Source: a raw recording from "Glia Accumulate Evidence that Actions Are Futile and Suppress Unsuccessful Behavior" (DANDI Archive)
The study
Paralysed larval zebrafish swim fictively in virtual reality. Tail electrodes record swim commands while a forward-drifting grating prompts swimming. In closed loop each swim moves the grating backward; in open loop this feedback is withheld, so swimming is futile. Light-sheet microscopy records calcium in neurons, radial astrocytes or both.

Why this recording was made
It is one of many collected to ask how the brain detects failing actions and switches between active and passive behaviour. The excerpt was placed around a randomly chosen stop in swimming, not picked for its content. Fish 20170127-1, 7 days old; GCaMP6f (488 nm) reports neuronal calcium. Brain from above, forebrain left, hindbrain right. Left panel: fluorescence. Right panel: dF/F against each pixel's 20th percentile in this clip, black 0 to white +61%. 150 frames, 0 to 55.02 s, about 0.37 s apart; open loop throughout. Grating forward at 0.5x speed to 9.8 s, then normal speed, except 1.5x at 27.9-28.2 s. Fictive swimming: 30 bouts 0.5-24.6 s, none detected 24.6-43.0 s, 11 bouts 43.0-53.7 s. Mean of 4 mid-depth planes, pixels binned 5x5, so single cells may blend; no motion or bleaching correction. Scale not recorded; the picture may be rotated or mirrored.

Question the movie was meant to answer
Does neuronal calcium change across the brain between swimming and non-swimming periods without visual feedback, and if so where and when?

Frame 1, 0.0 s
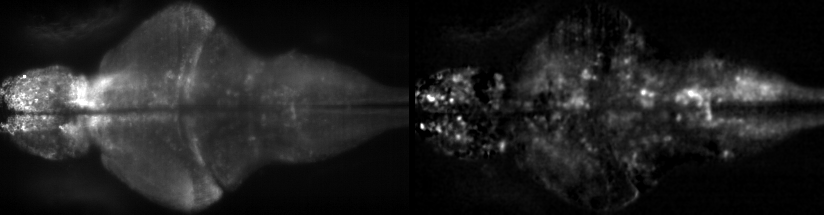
This larval brain turns visual drift into swim commands, and the experiment asks what its neurons do when those commands stop working. The small paired telencephalon lies in front, the broad optic tectum behind it, then the cerebellum and the hindbrain tapering into the spinal cord. In other work on larval zebrafish, forward optic flow passes from retina to pretectum, then to midbrain and hindbrain premotor neurons that drive tail motor circuits. Backward visual motion normally tells the fish that a swim succeeded. Here that feedback is withheld, so each bout fails. In the related study, noradrenergic hindbrain neurons signalled such failure and radial astrocytes accumulated it until swimming stopped; this recording reports only neuronal calcium.

The fish faces slow forward drift, about half a second before the clip's first detected bout. Its hindbrain is already active: patches near the midline and a band toward the spinal cord stand well above their own low level, more strongly on one side. This probably reflects visual drive, motor preparation or calcium left from swimming before the clip. Scattered telencephalic cells or small clusters are also elevated, while much of the tectum is only modestly raised, so activity is patchy rather than brain-wide. One frame cannot tie any of it to swimming.

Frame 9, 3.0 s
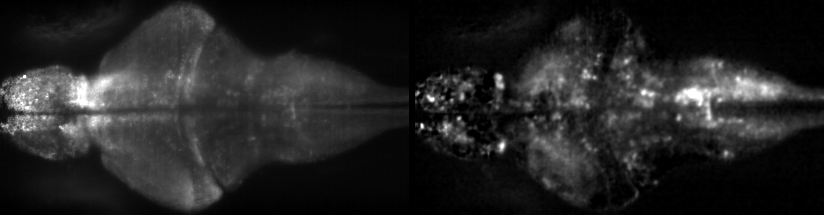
The hindbrain is active in pulses, as expected of motor-related circuits in a fish that is issuing bouts. Calcium in the midline-adjacent cluster and the band toward the spinal cord sags at 0.4, 1.1 and 1.8 s, recovers at 0.7, 1.5 and 2.2 s, then jumps within one frame to its highest level so far at 3.0 s. Peaks about 0.74 s apart lie close to the mean bout spacing of 0.8 s, although frames 0.37 s apart barely resolve such a rhythm. The two sides rise together, though one stays stronger, and a strand crossing the midline brightens with them; it probably contains neurites coupling the two sides. The fixed layout suggests the same population is repeatedly recruited, probably with each bout or group of bouts.

Both tectal lobes pulse in step with the hindbrain and brighten further at 3.0 s. The tissue is still and the drift unchanged, so this is probably swim-related modulation rather than vision alone; in other work, motor-related signals are widespread in this brain (PMC12889612). By contrast, a paired spot at the rear of the forebrain builds by about 1.1 s and persists without following the pulses. Nothing yet distinguishes a futility signal from ordinary motor activity.

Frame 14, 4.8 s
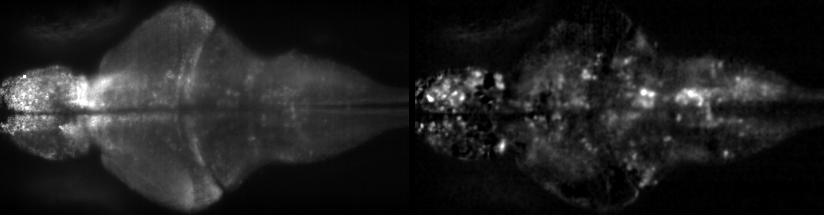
The hindbrain motor-related populations stay engaged for well over a second, then relax together. The band toward the spinal cord dips at 3.3 s, partly recovers by 3.7 s and holds to about 4.1 s, eases, then drops at 4.8 s along with the midline cluster and crossing strand. A single brief burst would probably have decayed sooner through GCaMP6f, so repeated firing across closely spaced bouts is likelier. The midline cluster loses less of its calcium than the band. A small midline-adjacent group farther forward behaves differently: it climbs smoothly to its highest level at 4.4 s and has barely fallen at 4.8 s, which suggests more sustained drive.

The tectum's diffuse elevation falls by about a third between 4.1 and 4.8 s, alongside the hindbrain and under unchanged drift, so steady visual motion alone does not explain it. The tissue is still, so this is a genuine calcium change. Telencephalic cells on one side brighten from 3.7 s and remain high as the hindbrain falls, so their activity is not locked to it. Both members of the rear-forebrain pair peak around 3.7 s and ease together by 4.8 s.

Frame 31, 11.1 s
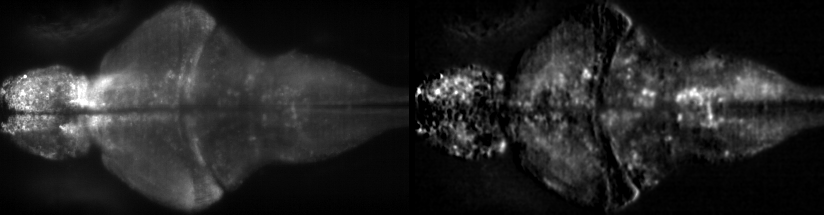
The hindbrain keeps cycling through recruitment and partial relaxation, as expected while the fish goes on issuing failed swim commands. Calcium in the band toward the spinal cord sags by 5.9 s, rebounds on both sides at 7.0 s, eases to a low at 10.0 s and is high again at 11.1 s. The midline cluster never empties, which fits closely spaced bouts topping up slowly decaying GCaMP6f, or some tonic drive. The band and crossing strand rebound beyond their 4.8 s level, whereas the cluster's brightest spot does not, so these populations probably differ in how they are recruited.

The 11.1 s rise follows the speed-up of the grating at 9.8 s, but a similar rise at 7.0 s came under slow drift, so it need not be a response to speed.

The tectum rises with the band at 7.0, 10.3 and 11.1 s. Displacement of the tissue accompanies the first and last of these and exaggerates borders, but the shared rise remains when displacement is allowed for. The movement itself may accompany swim attempts if paralysis is incomplete. The telencephalon on one side declines to about 7.8 s, then climbs steadily from 8.5 s. That build-up starts before the speed-up, so it was not triggered by it.

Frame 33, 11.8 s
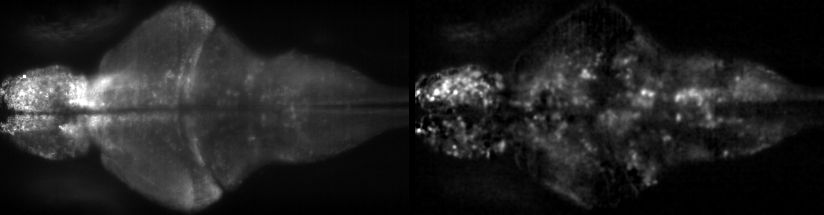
The band of neurons toward the spinal cord relaxes on both sides, probably as firing drops after its latest recruitment. Its calcium falls stepwise through 11.4 to 11.8 s, a smooth decline compatible with GCaMP6f decay between bouts or groups of bouts. The crossing strand fades too, leaving mainly a spot at one end. The midline cluster loses proportionately less, and the small midline-adjacent group farther forward does not fall at all, which strengthens the case that it receives more sustained drive than the band. The grating still drifts at normal speed, so constant visual motion does not hold the band active by itself.

The tectum's diffuse elevation eases with the band. The tissue is settling back at the same time, but the fall remains when displacement is allowed for, so it probably belongs to the same swim-linked pulse. Telencephalic cells on one side do the opposite and brighten further, continuing a build-up that began under slow drift. Discrete midbrain and anterior hindbrain foci remain. None of these separates a futility signal from visual or motor drive.

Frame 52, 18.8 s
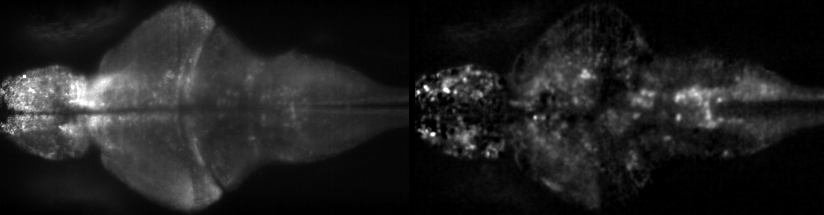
The hindbrain goes on being recruited under unchanged drift, still several seconds before swimming stops. Calcium in the band toward the spinal cord rises by 12.9 s, eases, and keeps pulsing: it is up at 15.5 and 16.2 s, low at 17.0 and 17.7 s and up again at 18.8 s with the midline cluster and crossing strand. The band's recruitment has neither waned nor built steadily, so it does not announce the coming stop.

The small midline-adjacent group farther forward does wane. It shows little of this pulsing and slides gradually from about 36% above its low level at 12.9 s to about 26% at 18.8 s, while the cluster stays strong. The two are therefore separable: the cluster follows bouts, whereas this group may carry slower drive that is already declining.

Telencephalic cells follow their own slower course: broad elevation on one side, highest near 12.2 s, shrinks by 15.5 s, a compact group peaks around 15.9 to 16.6 s, then fades. This probably reflects ongoing local activity rather than individual bouts, but displacement of such bright cells makes single spots unreliable.

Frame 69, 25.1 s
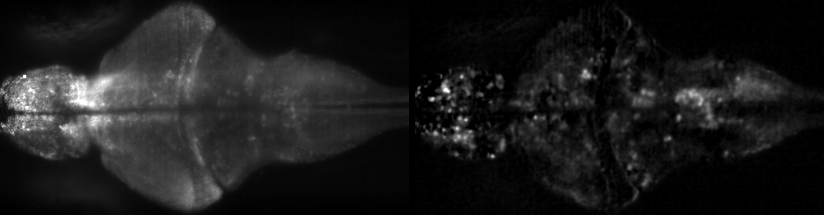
The fish has just fallen silent: its last detected bout ended about half a second before 25.1 s, and the hindbrain is only beginning to show it. The band toward the spinal cord was strongly recruited at 22.9 s, pulsed once more at 24.7 s, around the last bout, and is down on both sides at 25.1 s, while the midline cluster keeps much of its calcium. The stop therefore does not follow a gradual rundown of the bout-linked hindbrain. The small midline-adjacent group farther forward is different: it continues its slow slide, to about 20% above its low level, so some drive does wane before the stop. What remains could be decaying GCaMP6f or continued firing; similar dips occurred between bouts, so this drop alone does not mark the passive state.

The front of the telencephalon produces its own event: groups of cells on both sides flare together by 19.9 s, peak near 20.5 s, then largely fade by 22.2 s. The bilateral timing suggests shared input or coupling, but with unchanged drift and swimming continuing for several seconds, nothing ties it to the stop. The tectum falls in step with the band after 22.9 s and again by 25.1 s, more than the small displacement there would explain.

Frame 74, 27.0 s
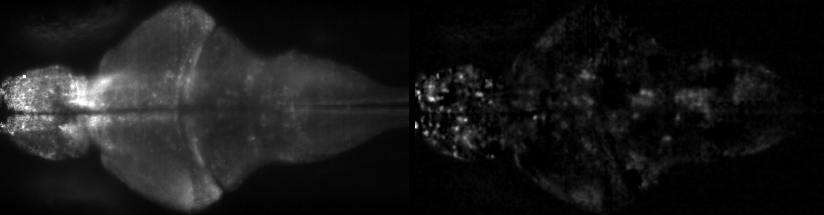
The hindbrain settles into the passive state: populations previously recruited again and again now decline without a rebound. The midline cluster fades progressively from 25.1 to 27.0 s, the crossing strand nearly disappears, and the band toward the spinal cord keeps only a weak patch, mainly on its stronger side. The tectum falls with them, so the quiet extends well beyond the hindbrain. Forward drift is unchanged, so this supports coupling to swim output rather than to vision alone. The fall probably combines reduced firing with GCaMP6f decay; the forward midline-adjacent group sinks more slowly, and telencephalic cells remain active.

The lateral margins of the cerebellum and hindbrain do the opposite. They brighten on both sides from 25.5 s, peak at 25.8 to 26.2 s and dim, but remain visible at 27.0 s, as do the hindbrain's outer edges flanking the band. A small displacement exaggerates the peak, yet the signal outlasts it. In another fish of this series, whose brain did not move, similar margins lit within about 2 s of its stop. They are therefore probably active. In other work lateral medullary GABAergic neurons suppress swimming and stay active in passivity (PMC12265949), but without a marker these margins cannot be assigned to them.

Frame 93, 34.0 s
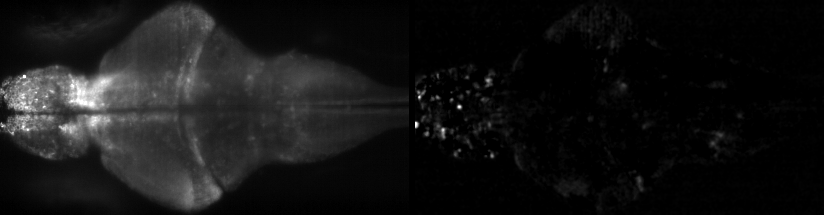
The hindbrain motor-related populations have now wound down as the fish stays passive under continuing forward drift. Calcium in the midline cluster holds a low plateau from about 28 to 30.3 s, more than 5 s after the final bout, then drops within a second and is almost gone by 31.8 s. A plateau is not what GCaMP6f decay alone would give, so some firing probably persisted into passivity. The forward midline-adjacent group fades steadily over the same seconds, and the tectum reaches its lowest level by about 31 s. The lateral hindbrain margins are still visible at 28.8 to 29.5 s, then fade. All sit near their own clip minimum, which need not mean zero firing.

A small lateral hindbrain group on the band's weaker side does the reverse: it climbs from about 28 to 34.0 s while its surroundings go dark. That course suits passivity-related activity, though one such rise cannot establish it.

The telencephalon quietens too, but scattered cells stay active. One front group flares at 29.9 to 30.6 s, then shrinks, and a compact spot near the midline is bright from about 31 s. The flare follows the brief grating speed-up by nearly two seconds, but a larger one at 19.9 s had no such trigger.

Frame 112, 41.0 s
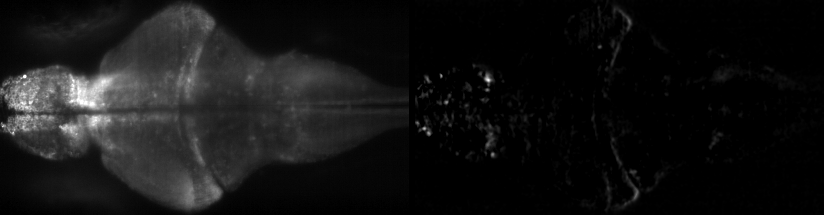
The fish stays passive under unchanged drift, and its hindbrain motor-related populations remain quiet, with no build-up yet in the band or midline cluster about 2 s before swimming resumes. The hindbrain is not wholly silent, because a one-sided group of neurons ramps and then collapses. A compact midline-adjacent spot climbs steadily through 35.1 s to a peak at 38.4 s, a short strand farther forward joins from about 37 s, and the lateral group already raised at 34.0 s is highest with them at 38.4 to 38.8 s. Spot and strand are nearly gone by 39.9 s, and the lateral group by 41.0 s. Their shared peak, and its end before swimming returns, would suit a passive-state signal that is being released. Gaze-related hindbrain neurons could ramp similarly, and eye position was not recorded.

Front telencephalic groups on both sides rise weakly at 35.1 s and again around 36.6 to 36.9 s, with no speed change nearby. A rear telencephalic group just in front of the earlier rear-forebrain pair strengthens over these seconds and persists, while that pair itself stays dark. A tectal patch brightens at 35.1 and 39.9 s, possibly neuronal. Tissue shifts at 37.7 and 41.0 s without detected bouts weaken my suggestion that shifts accompany swim attempts.

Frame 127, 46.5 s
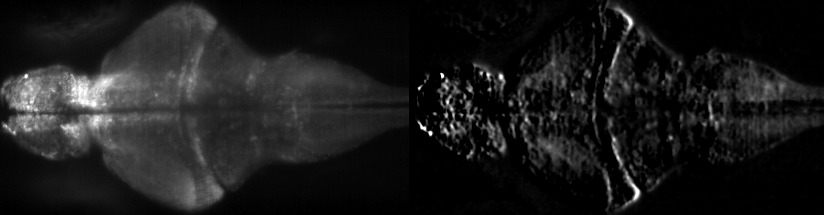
The fish switches back to active swimming, and its hindbrain motor-related populations are recruited again. Just before the first bout, at 42.8 s, the band toward the spinal cord is still silent; by 43.2 s, within one frame, it has risen on both sides. It sinks almost to baseline at 43.9 s, returns at 44.3 s and then climbs, and by 45.8 s activity spans much of the hindbrain, with the crossing strand faintly back. Drift is unchanged, so this supports coupling to swim output. No build-up precedes the switch here, though a small or deeper trigger could be missed. The recruitment starts well below its level before the stop and looks more diffuse, with only a weak midline cluster.

Both tectal lobes brighten diffusely with the band at 43.2 s, ease at 43.9 s and rise again from 44.3 s, with displacement too small to explain it. This again favours swim-related modulation. Most of the telencephalon stays near its passive level; the rear telencephalic groups that had strengthened during passivity persist, so they did not wait for swimming.

At 46.5 s a large tissue shift outlines almost every border, so the apparent brain-wide surge cannot yet be read as firing.

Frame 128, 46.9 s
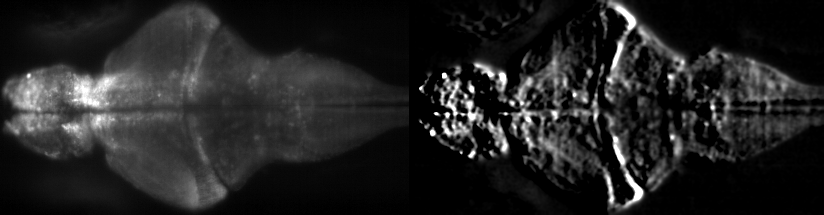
The fish shifts bodily within its active phase, and a wider recruitment of its brain is probably starting beneath the movement. The brain slides further toward the tail between 46.5 and 46.9 s, more than doubling its displacement: rear-facing borders of the telencephalon and tectum brighten while dark gaps open on their front-facing sides, and telencephalic cells break into paired bright and dark spots. Firing would not produce such pairing across unrelated regions, so much of the sharp detail is displaced tissue.

A diffuse rise remains when the displacement is allowed for. The midline midbrain, cerebellum and lateral anterior hindbrain all gain calcium over this single frame, and the band toward the spinal cord is also higher. Blur is strongest here, so this needs confirming with the brain at rest.

The displacement grows across frames, so it outlasts a single brief twitch. Residual muscle contraction during a strong swim attempt could cause it, but shifts also occurred in passivity, so slow settling of the preparation is possible.

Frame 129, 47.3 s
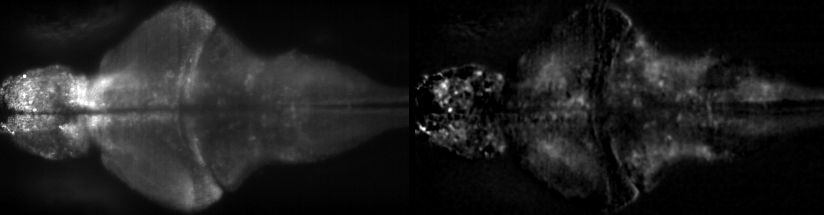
The brain springs back almost to its resting position within one frame, which reveals that much of it has been recruited. Telencephalon, tectum, midline midbrain, cerebellum and anterior hindbrain all stand well above their level at 46.2 s, the last frame before the large displacement, so the surge was partly genuine and movement had only exaggerated it. The quick return argues against the slow settling I suggested at 46.9 s and fits a transient, elastic displacement, perhaps from residual muscle contraction.

The strongest new recruitment is in the cerebellum and the lateral anterior hindbrain, which rise on both sides from about 5% or less to between 11 and 16% above their low level. These regions were barely active in the first seconds of renewed swimming. Together with the movement, this suits an unusually vigorous, struggle-like attempt; in other work such attempts increase when swimming is futile and precede passivity (PMC12265949). Tail vigour is not shown here, so that stays a guess.

The band toward the spinal cord remains raised, mainly on its stronger side, and the midline cluster is back at a modest level. Both tectal lobes are raised well away from their faint rims. Single telencephalic cells remain uncertain because of residual displacement.

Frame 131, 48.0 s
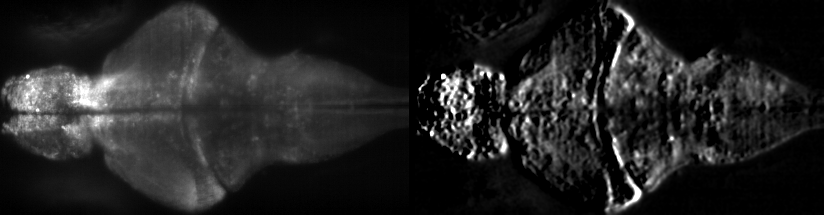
The fish's brain is moved again while it swims, first sideways and then toward the tail, so the near-rest position at 47.3 s was only a pause. At 47.6 s the midline and the telencephalic and tectal borders show bright-dark pairs across the body axis. By 48.0 s the pairing runs along the axis. Two directions in under a second fit repeated, incompletely blocked muscle contractions better than slow settling, though muscle was not recorded.

Beneath this movement the wide recruitment continues. At 47.6 s the hindbrain band and the midline cluster both rise again, the cluster to nearly two-thirds of its usual level before the stop, so the cluster has rejoined. By 48.0 s both ease. The cerebellar foci and lateral anterior hindbrain keep climbing on both sides over the same frames, so they do not simply follow the band.

One side of the telencephalon brightens strongly by 48.0 s. Its cells are split into bright and dark spots by the displacement, but that side remains higher when displacement is allowed for, so part of the rise is probably genuine. The tectum stays moderately raised.

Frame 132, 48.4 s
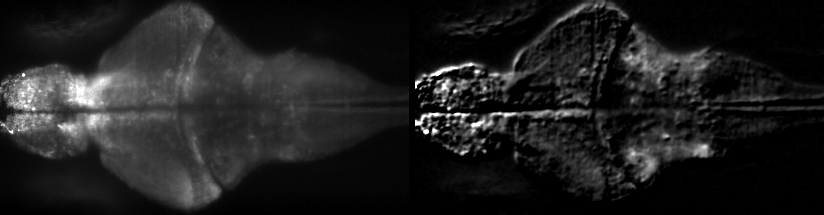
The cerebellum and lateral anterior hindbrain remain strongly recruited on both sides in this actively swimming fish. Soft, roughly mirror-image patches stand out behind the tectum at 48.4 s, with a bright one at the lateral hindbrain margin on one side and a weaker one opposite. The brain has meanwhile sprung back along its axis and moved sideways: one outer telencephalic and tectal border brightens, and the midline becomes a bright-dark pair. A simple sideways shift should affect opposite flanks oppositely, so brightening on both flanks favours calcium, although tilt or a depth change could contribute. These patches may carry motor or failure-related signals; one frame cannot separate them.

The band toward the spinal cord is clearly lower than at 48.0 s while the cerebellar foci hold their level, so the two are recruited on different schedules. Displacement makes the size of the band's fall uncertain.

The telencephalic surge looks smaller as the axial shift reverses, but displacement alters the cells differently in each frame, so this drop cannot be read as reduced firing. The rapid change of direction again suggests repeated muscle contractions.

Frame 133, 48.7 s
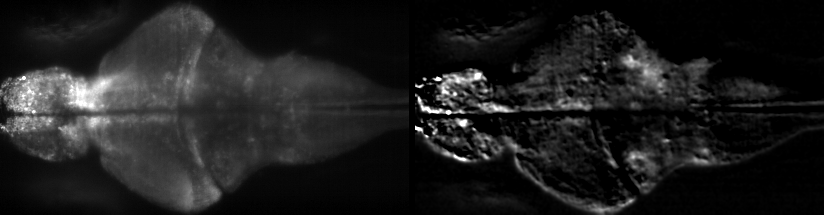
The cerebellar and lateral anterior hindbrain neurons stay active on both sides as the fish swims, with one cerebellar focus still strengthening. Their paired patches behind the tectum persist at 48.7 s although the brain has swung to the opposite side, lighting the other outer telencephalic, tectal and hindbrain border and reversing the bright-dark pair at the midline. A purely sideways artefact should have reversed too, so this strengthens the calcium reading from 48.4 s, though tilt or a depth change is still possible. The patch at one lateral hindbrain margin weakens but survives the reversal, so it too is probably active and was only exaggerated by position at 48.4 s. Motor drive and a failure signal remain indistinguishable.

A few compact telencephalic foci on one side move with the tissue and keep their spacing, so they are probably active cells; most other spots rearrange. The band toward the spinal cord is only faintly raised, mainly on one flank, while the cerebellum is near its highest level. The rapid swing again fits repeated muscle contraction better than slow settling.

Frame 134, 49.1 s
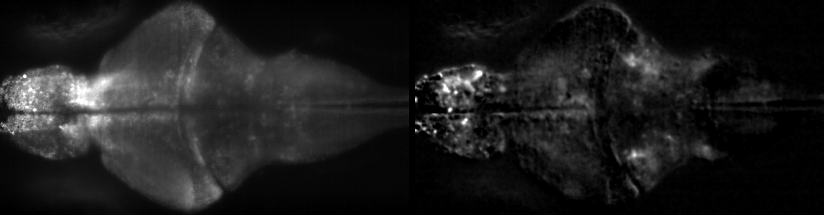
The fish's active phase now shows a more restricted pattern: cerebellar and lateral anterior hindbrain neurons remain elevated on both sides. Their paired signal has outlasted opposite sideways shifts and now the return towards rest, narrowing to compact foci behind the tectum as the outer borders fade. That makes calcium the likelier source, although motor and failure-related signals still cannot be separated.

The band toward the spinal cord and the midline cluster have both fallen to about a third of their 47.6 s level. Bouts continue in this period, so this may be a lull between them, but residual displacement could hide some activity. Small patches persist at the lateral hindbrain margins on both sides, dimmer than before; their edge position keeps their exact size doubtful.

In the telencephalon, several compact foci on one side and one near the midline on the other keep their arrangement while broad brightness falls away, so they are probably active cells. The tectum keeps a modest diffuse elevation as the shift relaxes, so movement does not account for all of it.

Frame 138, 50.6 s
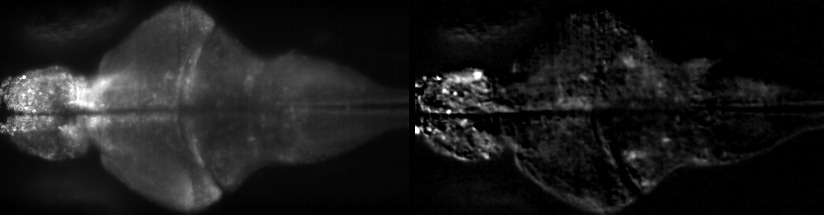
The hindbrain band toward the spinal cord is recruited again, so its low level at 49.1 s probably was a lull within active swimming. Its calcium rises on both sides by 49.9 s and remains raised at 50.2 s, more on the stronger side, when the brain is back at rest and displacement is a poor explanation. The midline cluster rises with it, though to only about a third of its usual level before the stop. By 50.6 s the band looks lower, but a new sideways shift prevents a firm reading.

The rest position at 50.2 s also confirms the wider recruitment: one side of the telencephalon, the midline midbrain, the tectum and the cerebellum are all well above their level at 46.2 s. The cerebellar and anterior hindbrain foci persist through 50.2 s, then dim on both sides alike. They were high while the band was low, so they do not simply follow it; that still does not make them a failure signal.

Compact telencephalic foci keep their spacing through sideways and headward shifts, strengthening the case for active cells, while one spot beside the midline fades. These quick reversals again suggest residual muscle contraction.

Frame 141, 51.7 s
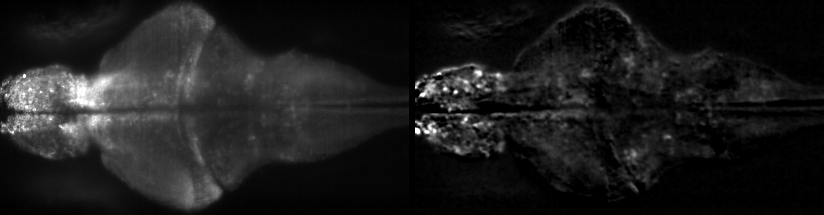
The hindbrain band toward the spinal cord is briefly recruited again within the active phase, as expected if bouts continue. It is weak at 51.0 s, rises on both sides at 51.3 s, more on its stronger side, and fades by 51.7 s. The brain is displaced the same way at 50.6 and 51.3 s, yet the band is clearly higher at 51.3 s, so calcium is a better explanation than position, although tilt could add to it. The midline cluster rises and falls with the band, but stays well below its usual level before the stop.

The cerebellar and anterior hindbrain foci are past their peak and sinking slowly, with a small bump alongside the band at 51.3 s. A slow decline carrying small bout-linked steps would suit either lingering effort or slow calcium clearance, and it does not identify a failure signal.

The brain reverses sideways at every frame, which fits muscle contraction escaping paralysis; sampling is too slow to give its rhythm. Compact telencephalic cells on one side persist, while a spot beside the midline on the other brightens, probably renewed firing.

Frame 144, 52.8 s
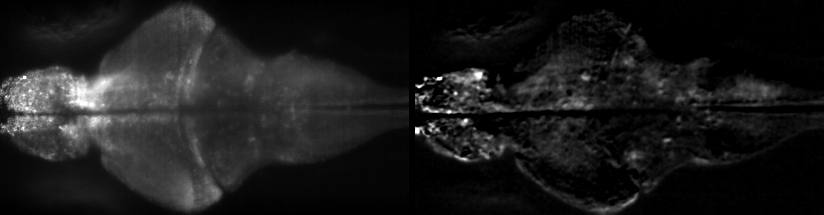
The hindbrain band toward the spinal cord is probably recruited once more as the fish goes on swimming in its last second or so of detected bouts. The brain still swings sideways at every frame, so alternate frames offer the fairest comparison: the band and crossing strand are slightly higher at 52.4 s than at 51.7 s and no lower at 52.8 s than at 52.1 s. That small rise, mainly on the stronger side, fits continued motor drive. The midline cluster stays at about a third of its usual level before the stop.

The cerebellar and anterior hindbrain foci go on sinking slowly, and both sides fall together in matched positions, so they still behave as a pair. Compact midbrain foci and the midline midbrain hold through both positions, probably local firing that has outlasted the earlier surge.

A front telencephalic group fades in both matched comparisons. One of two neighbouring compact cells dims while the other persists, suggesting individual activity rather than a shared state change.

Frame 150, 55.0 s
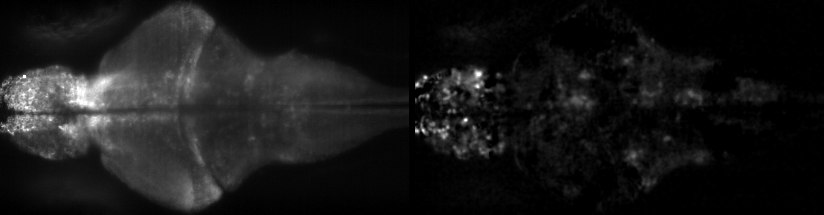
The hindbrain motor-related neurons are recruited by the closing bouts, then relax. The band toward the spinal cord, crossing strand and midline cluster rise together at 53.2 s, ease, and rise again at 53.9 s, around the last detected bout. All then fall through 55.0 s, including between frames in matched positions. The cluster keeps more of its calcium than the band, as after the first stop. The forward midline-adjacent group, low since swimming resumed, also brightens, to its highest level of this phase at 54.3 s, and stays partly raised.

Sideways displacement recurs at 54.7 s, a second after the last bout, so these swings need not be swim contractions; undetected muscle activity is possible.

The tectum's soft elevation fades with the band, while cerebellar and anterior hindbrain foci and many telencephalic cells persist. Across the clip, the hindbrain band and tectum follow swimming bout by bout. The telencephalon ignores single bouts yet was much quieter overall in the passive period, when only scattered cells stayed active. With 1.3 s of silence, a lull and a new passive period look alike, and no futility signal is isolated.

